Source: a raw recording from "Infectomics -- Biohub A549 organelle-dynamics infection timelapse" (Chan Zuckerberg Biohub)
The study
The archive films live A549 human lung adenocarcinoma cells carrying fluorescent reporters, in 3D over time on a combined label-free and light-sheet microscope, uninfected or infected with Zika or dengue virus. With this marker there are 9 uninfected fields and 45 dengue fields (MOI 5).

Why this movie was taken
It is one dengue field (MOI 5) of that collection, not chosen for what it shows. Left panel, fluorescence: green is G3BP1, a cytosolic protein that gathers in stress granules; magenta is pAL40, a viral infection reporter. The record does not explain its design; sensors of this kind are generally anchored in the endoplasmic reticulum and move into the nucleus once cut by the viral protease. Right panel: label-free phase of the same field, one plane, not recorded (black) in frames 1-10, 12, 20-21, 26-28, 30-31 and 35-40. 67 frames, 30 min apart, 5 to 38 h after infection (archive timing); 0.227 µm per pixel. Fluorescence is a projection that may miss part of the cell depth, shown at gamma 0.7 with fixed contrast; bright parts can saturate. Bleaching, drift and focus are uncorrected.

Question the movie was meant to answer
Do the distributions of G3BP1 and the infection reporter, and the cells' appearance, change over time after dengue virus is added, and if so when and in which cells?

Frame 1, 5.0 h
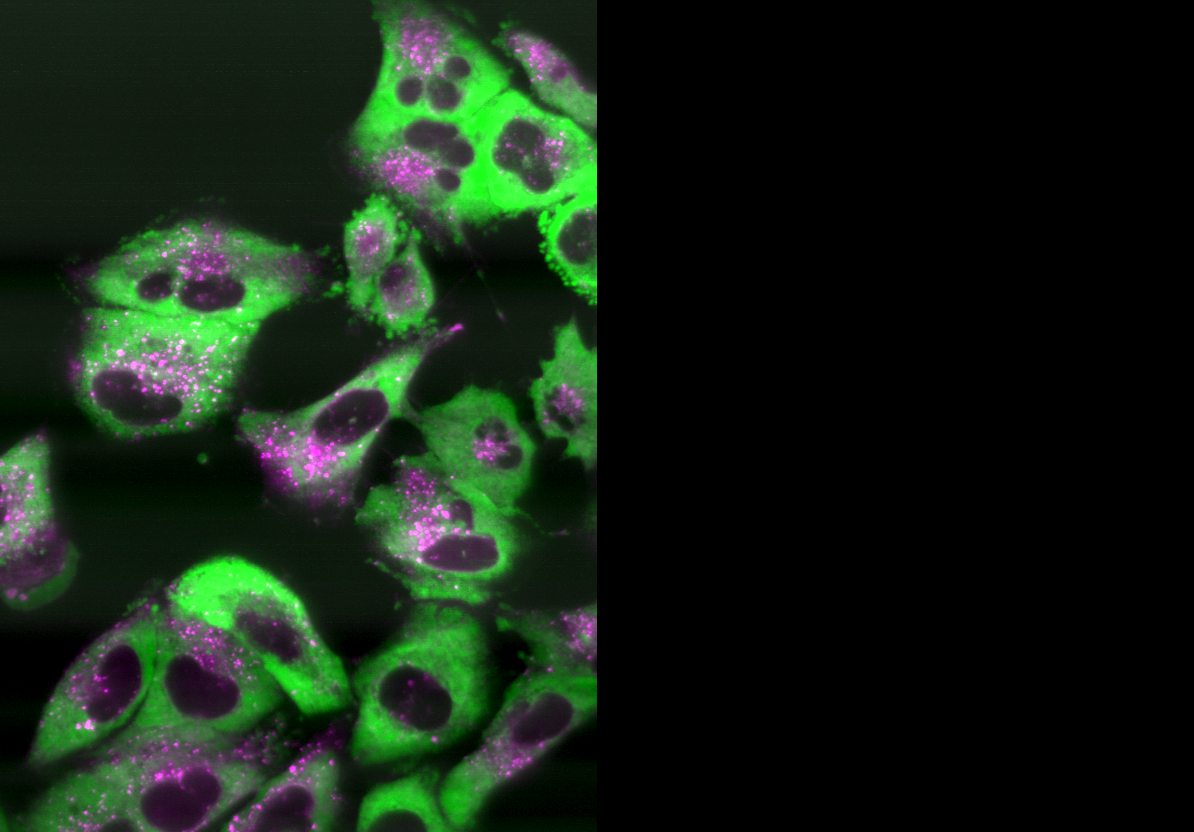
These A549 lung epithelial cells are at rest with respect to both reporters, 5 h after dengue virus was added. G3BP1 is an RNA-binding protein that normally stays dissolved in the cytosol. When translation initiation stalls and untranslated mRNA accumulates, it condenses with that RNA into stress granules. Here it fills the cytoplasm smoothly and is excluded from the nuclei, with no clear granules, so no cell shows a stress response; the differences in brightness between cells probably reflect expression level and cell thickness.

The infection reporter pAL40 is low in every nucleus, so there is no sign yet of cleavage by viral protease. Instead it sits in a haze and many puncta, often clustered beside the nucleus. An intact ER anchor would predict a network, so the puncta may be reporter collected in lysosomes or other vesicles; they are not evidence of infection. The few dots over nuclei may lie above or below them in the projection.

Several cells have lobed or multiple nuclei, and a few carry small G3BP1-filled beads along their edges, so the population is already varied. In other work, dengue proteins build up over roughly the first day, and flaviviruses often suppress stress granules. The movie tests whether pAL40 enters nuclei, and whether G3BP1 condenses before, with or without that switch.

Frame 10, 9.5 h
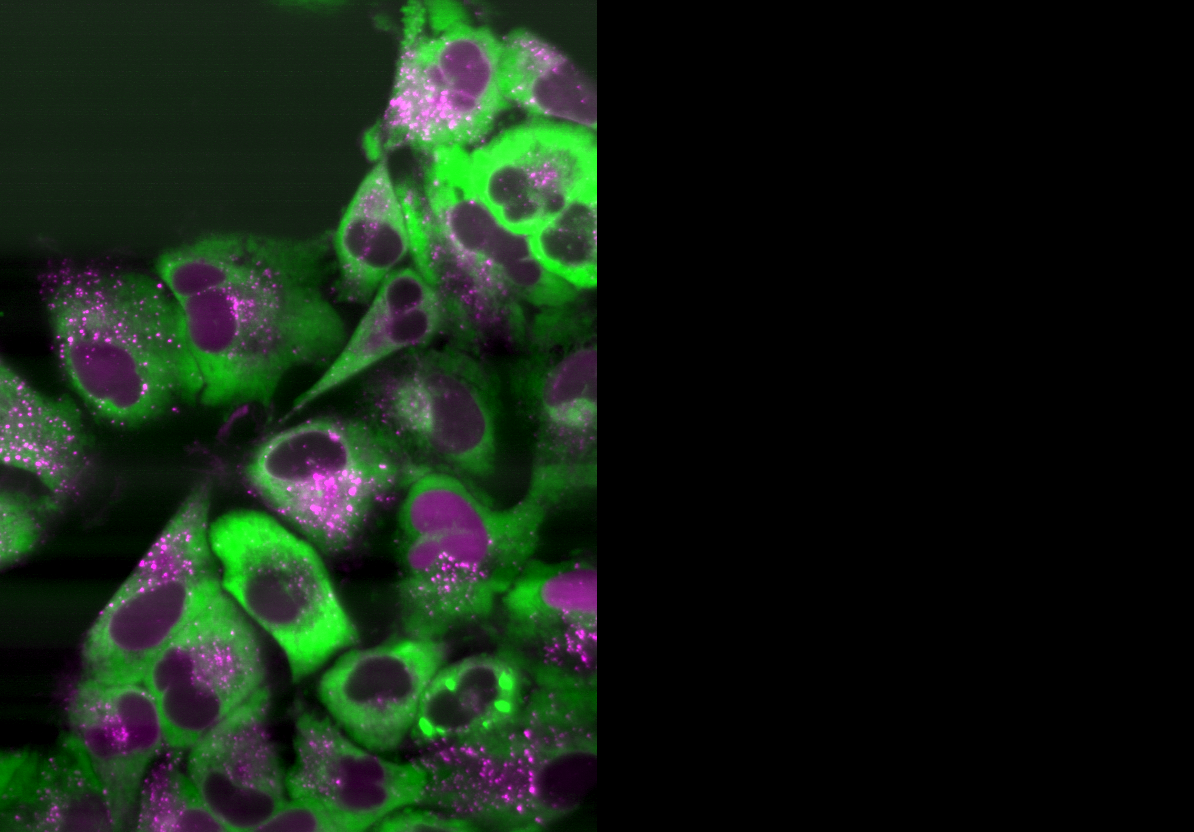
The first cells now behave as if dengue protease is active, while a different cell forms stress granules. In the central cell with a lobed nucleus, pAL40 begins filling the nucleus at about 6.5-7 h and keeps rising to 9.5 h. Its cytoplasmic puncta remain, so those probably hold reporter that is not released. A cell at the right edge has a similarly bright nucleus, and several others show weaker rises, suggesting that infection advances unevenly. In uninfected fields at the same time, typical nuclei stay no brighter than the cytosol, so the strong filling fits infection; the faint rises are not yet separable from the uninfected range.

Lower down, a cell rounds up at 7 h and by 7.5 h two daughters lie in its place, so division continues. By 8.5 h, within an hour or so of division, one daughter has condensed G3BP1 into several large granules at its periphery, and they persist at 9.5 h; its sister stays smooth. The granule-bearing cell has little nuclear pAL40, whereas the bright-nucleus cells keep G3BP1 dispersed. Early viral RNA sensing, recovery from division, or stress unrelated to infection could explain this; one cell cannot decide.

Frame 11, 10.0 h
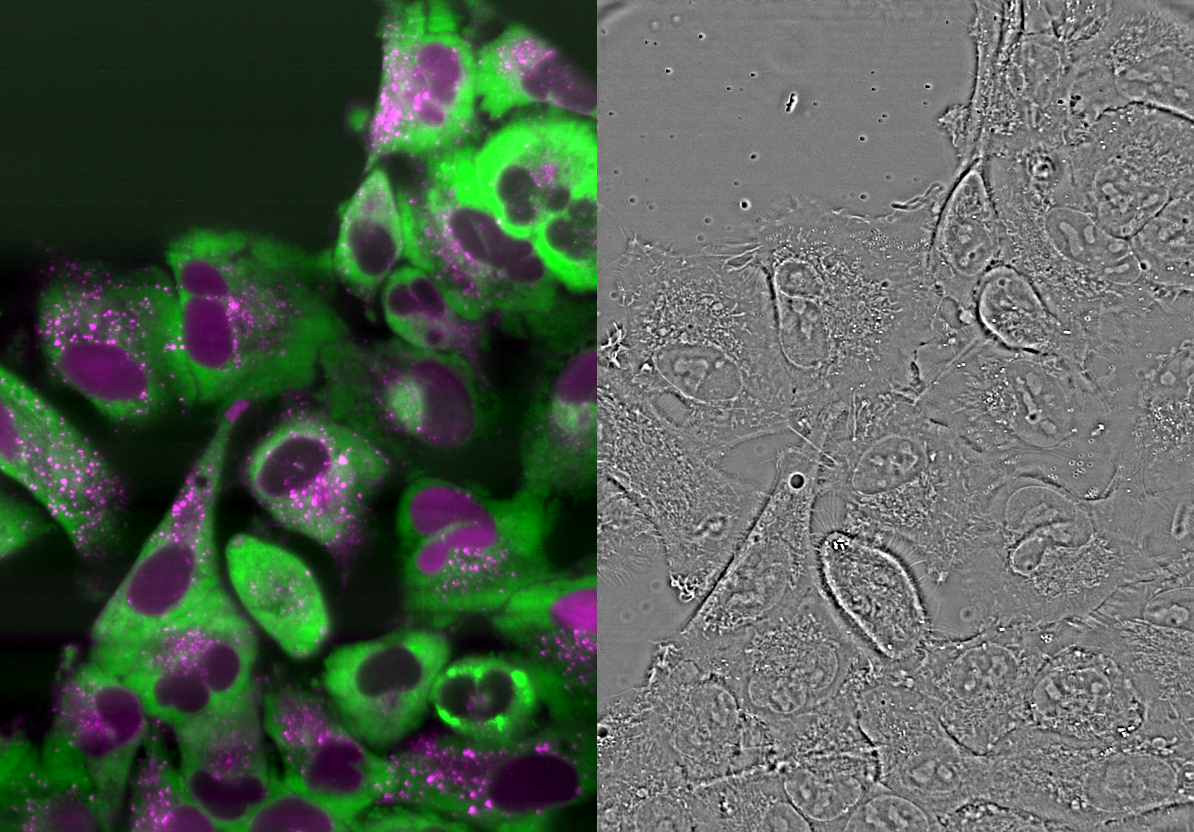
The stress response deepens in the one granule-bearing daughter: G3BP1 now forms more, partly merged granules around most of the cell's margin, while the cytosol between them looks depleted. This fits continued recruitment of stalled mRNA and protein into condensates. Its nuclear lobes remain low in pAL40 and its sister stays smooth, so the response is still confined to this cell. The central lobed-nucleus cell keeps strong nuclear pAL40 with dispersed G3BP1, so the two states remain separate.

The G3BP1-rich cell beside the center contracts into a compact oval, and G3BP1 now covers the area where its nucleus was excluded. It is probably entering mitosis, with its nuclear envelope opening, although cytoplasm overlying the nucleus could look similar. Phase shows its thick edge and fine retraction fibers.

The first phase image shows most neighbors still flat and attached, with clear nuclei and nucleoli, including the reporter-positive cell; infection, if present, has not yet caused obvious damage.

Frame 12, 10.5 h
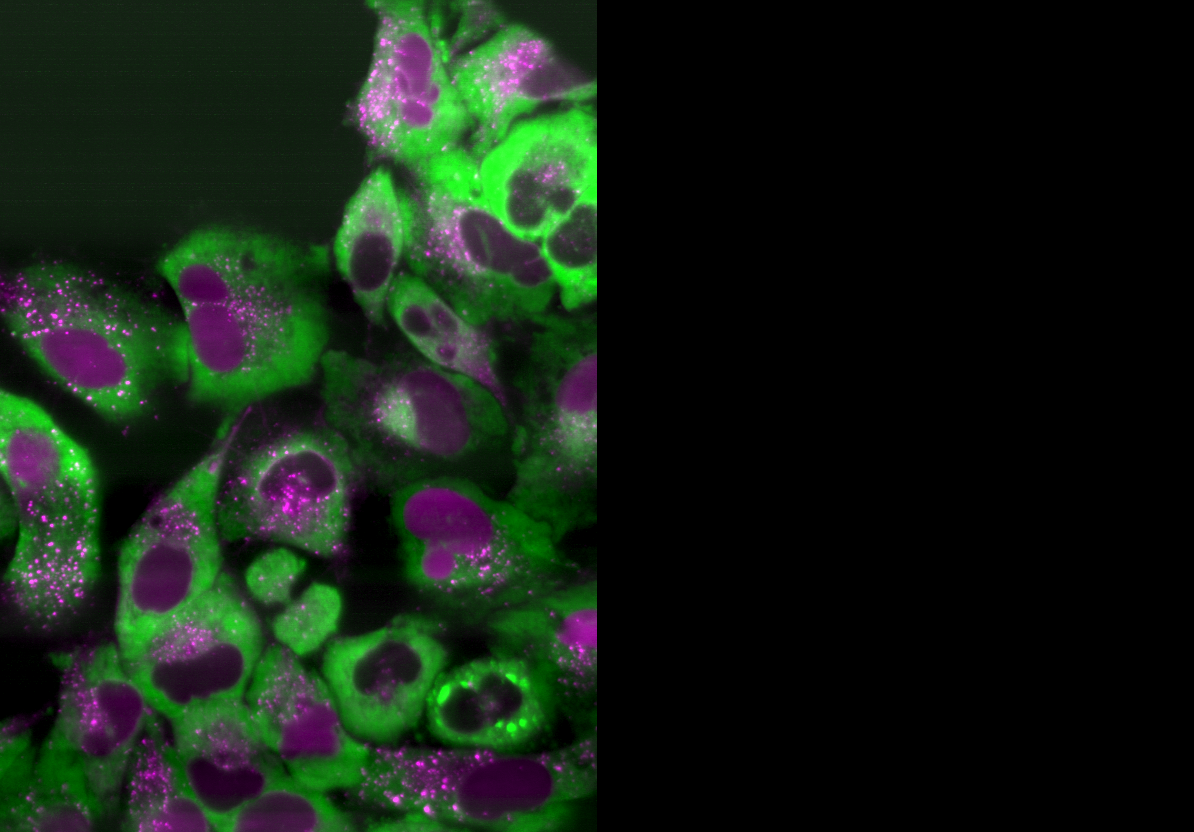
The G3BP1-rich cell completes division: two compact daughters now lie where the single oval cell was, so the 10.0 h view did catch it in mitosis. G3BP1 is shared between both and stays smooth, with no granules, so division itself does not trigger the condensation seen in the earlier daughter. Neither daughter yet shows a clear nuclear void, probably because their nuclei are still small and re-forming; nuclear pAL40 cannot be judged in them until import is restored.

In the granule-bearing cell, G3BP1 now sits in more separate, rounded granules, and the cytosol between them looks fuller as the cell spreads. This could be early partial disassembly or simply granules rearranging as the cell flattens. Its sister stays smooth.

The central lobed-nucleus cell retains strong nuclear pAL40 with dispersed G3BP1. A nucleus below the new daughters looks somewhat brighter, but one frame is not enough to call it protease activation.

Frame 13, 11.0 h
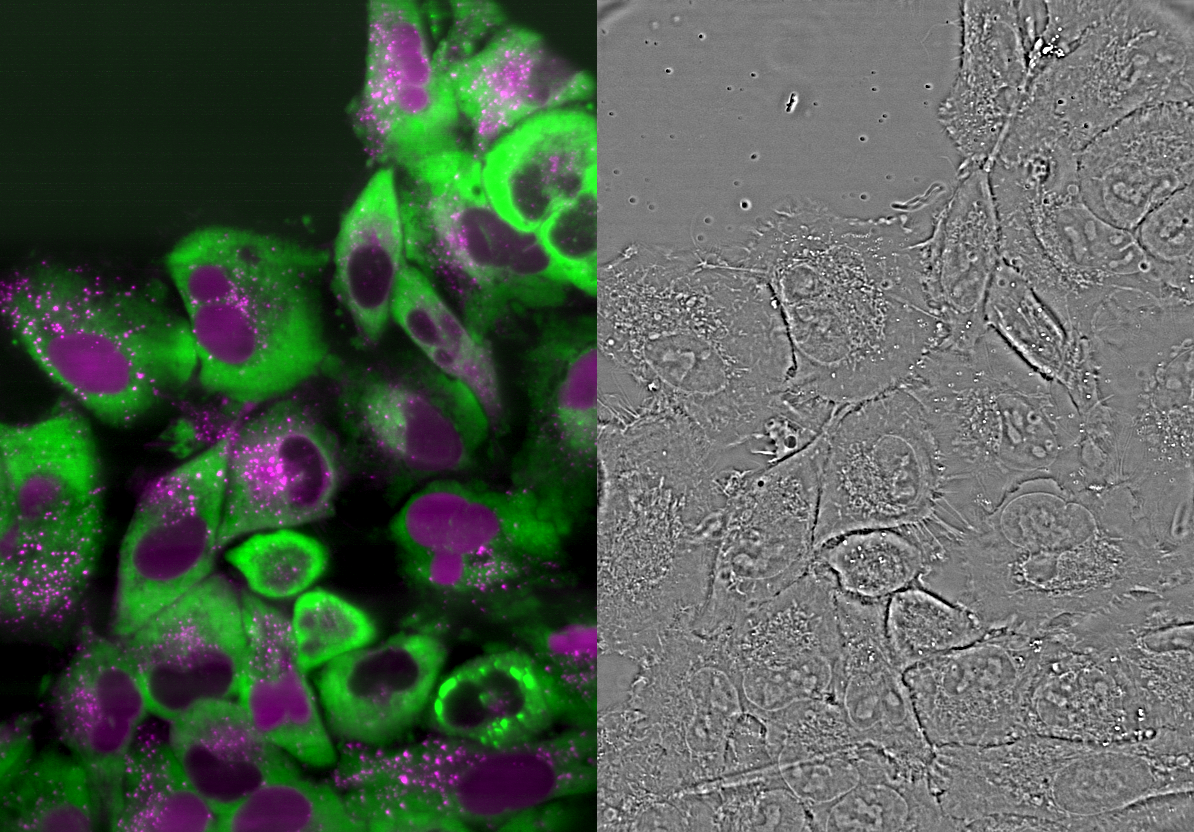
The two new daughters are rebuilding their interphase compartments. G3BP1, which filled both evenly at 10.5 h, now forms a bright cytoplasmic rim around a dimmer center. This fits nuclear envelopes re-forming and G3BP1 being excluded again, although the remaining central signal could be cytoplasm above or below the nuclei or incomplete exclusion. Both daughters are spreading, but phase still shows thick, compact bodies. They have no granules and little central pAL40, so neither stress nor protease activity is evident yet.

In the granule-bearing cell, G3BP1 again forms bright, partly merged granules along one margin, with others elsewhere. This weakens the early-disassembly reading at 10.5 h; rearrangement is more likely. Its nuclear pAL40 stays low, and phase shows it attached and flat.

The nucleus below the new daughters remains bright with pAL40, making cleavage there more plausible. Its G3BP1 stays dispersed, as in the central lobed-nucleus cell, where phase still shows a spread cell with intact nuclear outlines.

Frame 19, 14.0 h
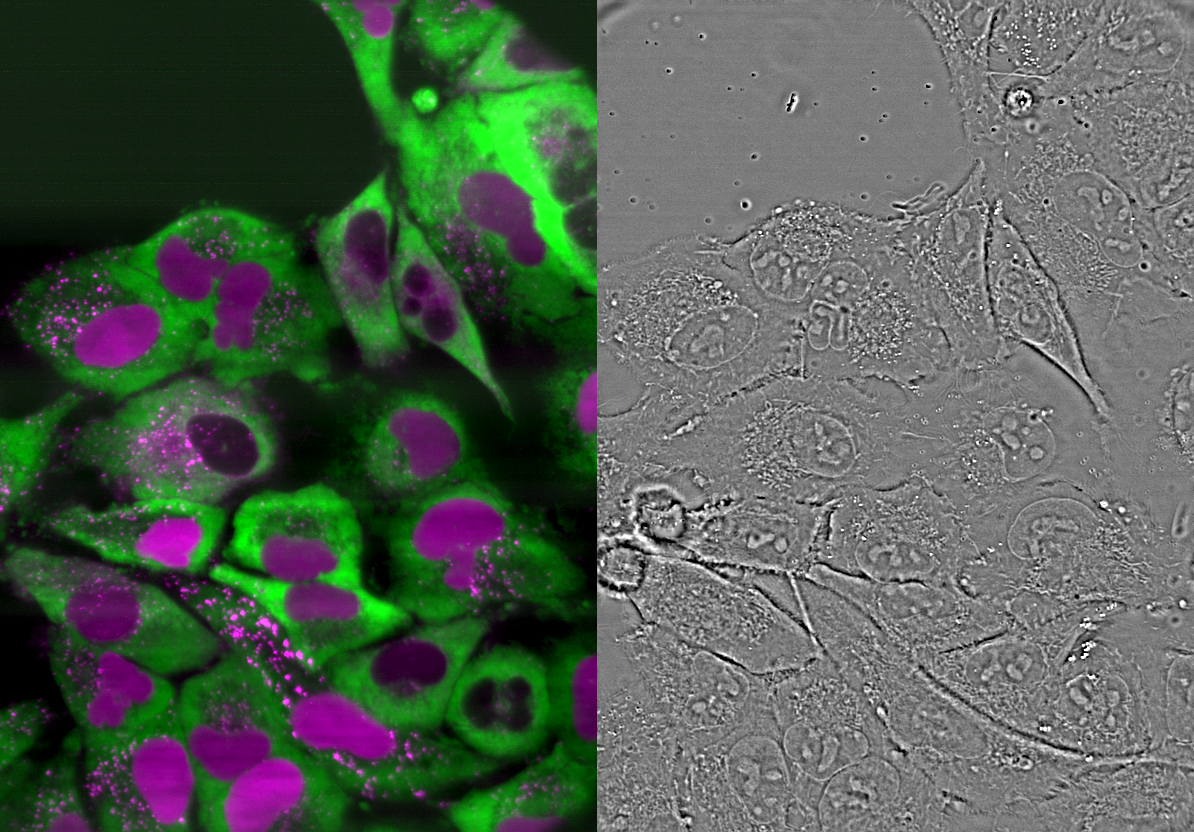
The stress response reverses while nuclear pAL40 spreads to more cells. The granule-bearing daughter still has many granules at 11.5 h, fewer at 12 h and none by 12.5 h. G3BP1 then stays smooth through 14 h, so the condensates dissolved, probably as stalled mRNAs returned to translation. Viral suppression is possible, but low nuclear pAL40 gives it no support.

The cell below the earlier daughters brightens sharply by 12 h and now has one of the strongest nuclear pAL40 signals, strengthening the case for cleavage; its G3BP1 stays dispersed. Several lower neighbors rise too, while the cell with a large perinuclear puncta cluster keeps a dark nucleus.

A binucleate cell rounds up at 11.5-12 h and yields two daughters by 12.5 h. Their irregular nuclei, like those of the earlier daughters, gain pAL40 as they re-form. Re-import of released reporter could explain this without new cleavage. Another cell rounds at 13.5 h, and phase now shows two round bodies there, probably daughters, so cell cycling continues.

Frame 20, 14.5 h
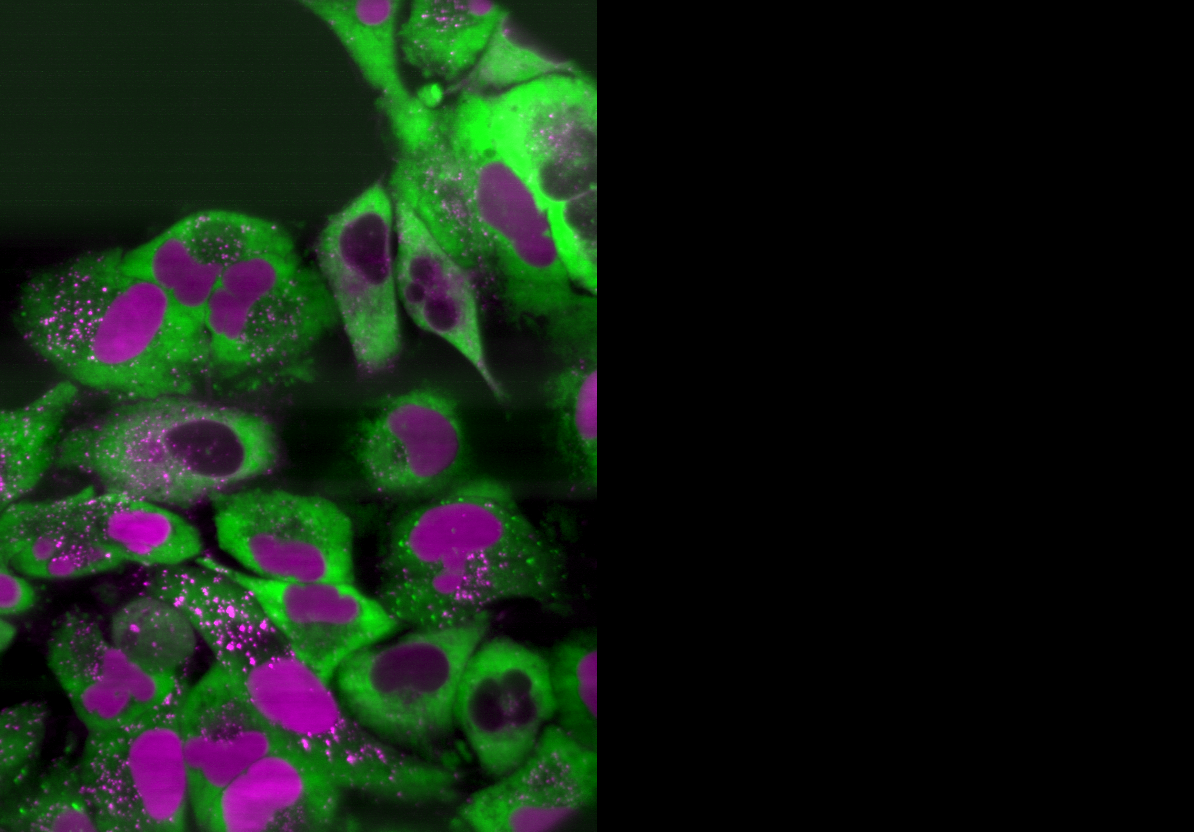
The spread cell beside the large pAL40-puncta cell has rounded up within 30 min, probably to enter mitosis. Its pAL40-filled nucleus is no longer distinct, and pAL40 and G3BP1 now mix through one sphere, as expected if the nuclear envelope has opened. Early death could also round it, and there is no phase image to check. Its dim signal may mean that much of the tall cell lies outside the projected depth.

At the left edge, where phase suggested two daughters, cells with pAL40-containing nuclei or nuclear lobes are now visible. The daughters are probably flattening back into the imaged depth.

The central lobed-nucleus cell now shows small G3BP1 dots around its margin, its first hint of foci alongside strong nuclear pAL40. Similar dots appear at other cell edges, so a shift in imaged depth or beads of thin cytoplasm could explain them; they are not yet convincing stress granules. Elsewhere, nuclear pAL40 shows no clear new activation.

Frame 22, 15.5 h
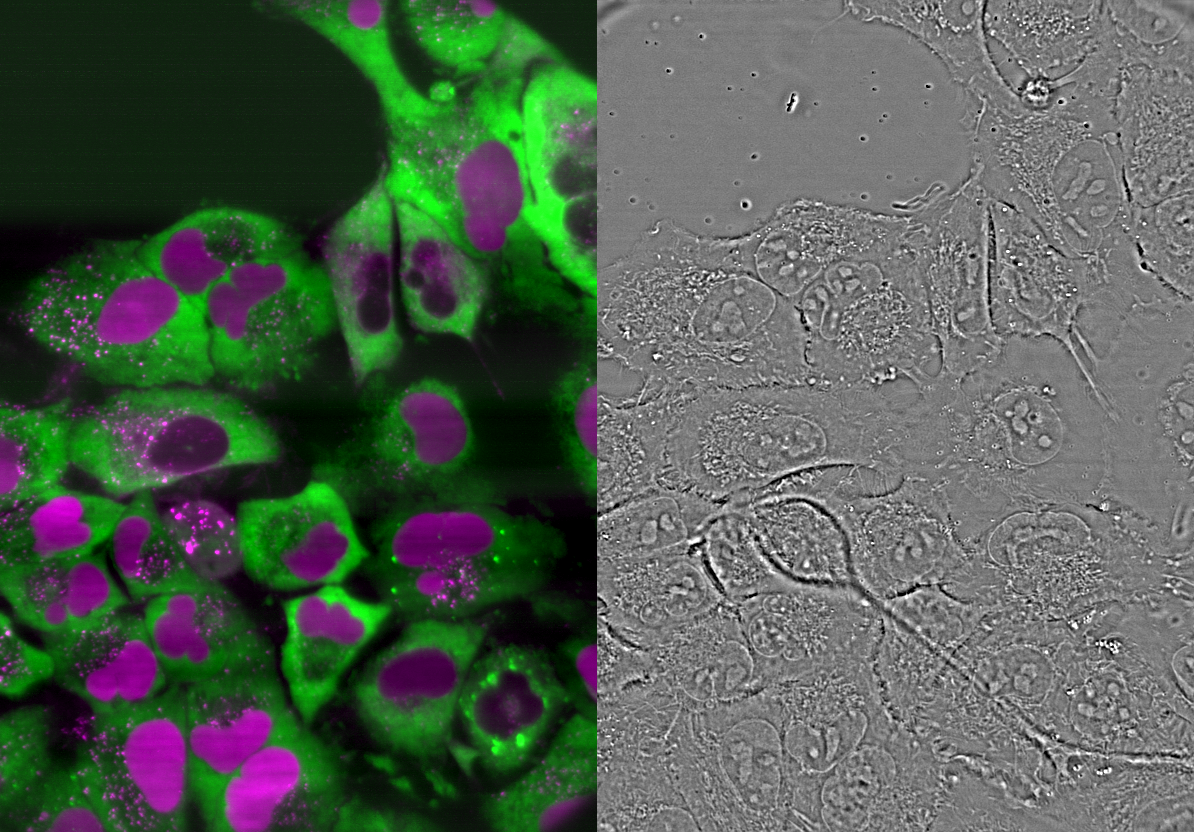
A second wave of stress granules begins in the same daughter that made them earlier; it can be followed without a break since 12.5 h by its lobed nucleus and its place beside the smooth sister. Small G3BP1 granules appear along its margin by 15 h and are larger and brighter at 15.5 h, nearly as extensive as in the first wave. Translation there is probably stalling again. Stress granules that form and dissolve repeatedly are known in interferon-treated cells infected with hepatitis C virus [PMC4996823]. Its nucleus is still dim, but pAL40 there is no longer clearly below the cytosol as it was at 12.5-14 h. A first trace of cleavage is possible, though cytoplasm above or below the nucleus could add signal, so dengue is unproven as the cause. The marginal dots in the central pAL40-positive cell persist and sharpen into a few bright foci, making small G3BP1 condensates there more plausible than at 14.5 h.

The large-puncta cell pulls in and rounds up by 15.5 h; its strong nuclear pAL40 disperses while puncta remain, suggesting envelope opening at mitosis, though early death is possible. Phase shows its thick body trailing a long retraction fiber. The earlier sphere is gone, and spread cells with pAL40-filled nuclei lie there, favoring division over death, although I cannot pair the daughters securely.

